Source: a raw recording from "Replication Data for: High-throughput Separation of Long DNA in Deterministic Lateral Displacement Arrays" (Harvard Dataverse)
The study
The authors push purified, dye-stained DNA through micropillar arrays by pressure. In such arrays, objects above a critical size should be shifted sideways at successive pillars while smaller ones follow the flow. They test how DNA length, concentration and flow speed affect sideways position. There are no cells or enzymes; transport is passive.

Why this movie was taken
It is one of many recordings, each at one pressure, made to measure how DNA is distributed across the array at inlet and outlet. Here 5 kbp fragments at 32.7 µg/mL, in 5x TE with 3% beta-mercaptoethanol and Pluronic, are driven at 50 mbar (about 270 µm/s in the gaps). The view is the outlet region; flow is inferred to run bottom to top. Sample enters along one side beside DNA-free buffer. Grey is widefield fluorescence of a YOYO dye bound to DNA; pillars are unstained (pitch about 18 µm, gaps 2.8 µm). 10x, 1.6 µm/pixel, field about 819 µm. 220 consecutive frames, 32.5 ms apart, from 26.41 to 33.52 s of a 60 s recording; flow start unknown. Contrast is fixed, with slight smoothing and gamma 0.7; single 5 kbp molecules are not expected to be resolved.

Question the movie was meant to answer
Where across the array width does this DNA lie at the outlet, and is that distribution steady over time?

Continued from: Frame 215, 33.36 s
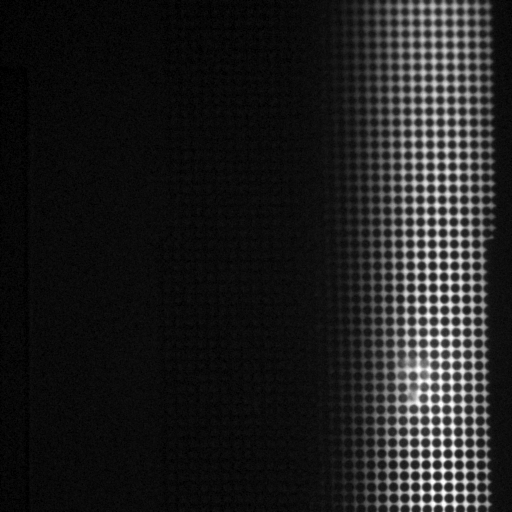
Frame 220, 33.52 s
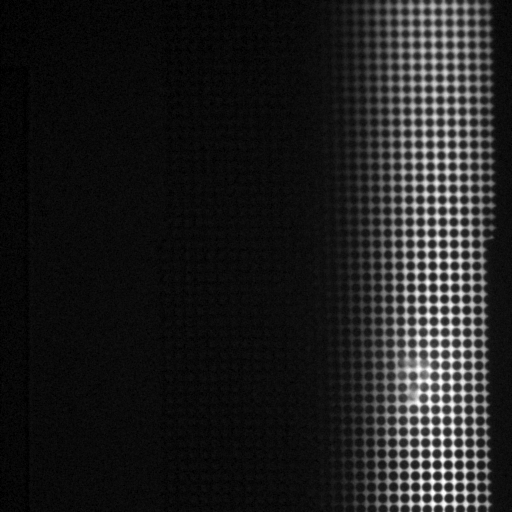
The DNA stream ends the recording as it began: over this last 0.16 s the YOYO band keeps its columns and inner fade, and the patch stays fixed. At roughly 200 µm/s, the time since the first frame is long enough for typical DNA to cross the field about 1.7 times, so the band is held in place by a constant supply of passing molecules. The two bright specks on the buffer side have not yet left.

Within this 7 s window, then, DNA leaves steadily in a stream near its own wall, densest about 80 µm in and fading inward. Its edge moved by well under a micrometre and its brightness by about 1%. Small coils mainly following the fluid remain the simplest explanation for most of the DNA. The depletion beside the wall hints at partial displacement, and the matching inlet profile is needed to measure it. The rare specks show that the pillars do carry larger objects across into the buffer.

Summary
Pressure carries YOYO-stained 5 kbp DNA through a pillar array beside DNA-free buffer. Molecules above the critical size should be bumped along the tilted pillar columns into the buffer, while smaller coils weave through with the fluid. A relaxed 5 kbp coil is probably 0.3 to 0.4 µm across, below a critical diameter of about 0.6 µm from a rule for rigid spheres (PMC7770818), so it probably mostly follows the flow.

At 26.41 s the DNA already forms a band near its own wall, and the band keeps its profile through 33.52 s, with no visible waves or second stream. The DNA is visibly moving: brightness variations of about 1%, probably chance differences in molecule number, drift downstream at about 200 µm/s (range 60 to 290). Typical DNA crosses the field in about 4 s, so a constant supply maintains the band. A few isolated bright specks also cross the buffer side. One, in view from 27.5 to 31.15 s, stays in a single column lane and so shifts sideways with the tilt, as a bumped object should. A hazy patch stays fixed throughout and is probably a device flaw holding DNA solution.

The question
The movie answers this for 7 s of the recording. The array is about 530 µm wide. The DNA is densest about 80 µm from its wall, stays above half of that out to about 150 µm, a bit over a quarter of the width, and falls to 5% by about 240 µm. The distribution is steady: the inner edge moves by well under a micrometre and the brightness by about 1%, as the matching frames at 26.41, 29.40 and 33.52 s show. It cannot show steadiness over the whole 60 s. Most DNA is not fully bumped, but partial displacement is possible, and measuring it needs the inlet profile.

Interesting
1. DNA is depleted beside the wall: the second column carries roughly 30% less than the densest ones. In the matching recording at 500 mbar the stream is densest at the wall and half as wide, so illumination and blur do not explain it. Partial displacement at low speed, or buffer entering along the wall at the inlet, could. That the dip is real is fairly certain; its cause is not. Compare inlet and outlet profiles at several pressures with those of a small free dye.

2. Rare bright specks travel in the buffer, 280 to 400 µm from the DNA-side wall. The best-tracked one averages about 230 µm/s and moves sideways about 20 µm, one column pitch, while crossing the field. They are probably DNA clumps or long molecules bumped out of the stream, giving a built-in contrast to the band; debris is not excluded. Image them at higher magnification, and repeat after DNase treatment of the sample.

3. The hazy patch glows only as far as the DNA stream reaches it, in proportion to the DNA beside it, and sits on the same pillars in other recordings. It is probably DNA solution over damaged or poorly sealed pillars rather than stuck DNA. Confidence is moderate. Focus through it, or fill the device with free dye.

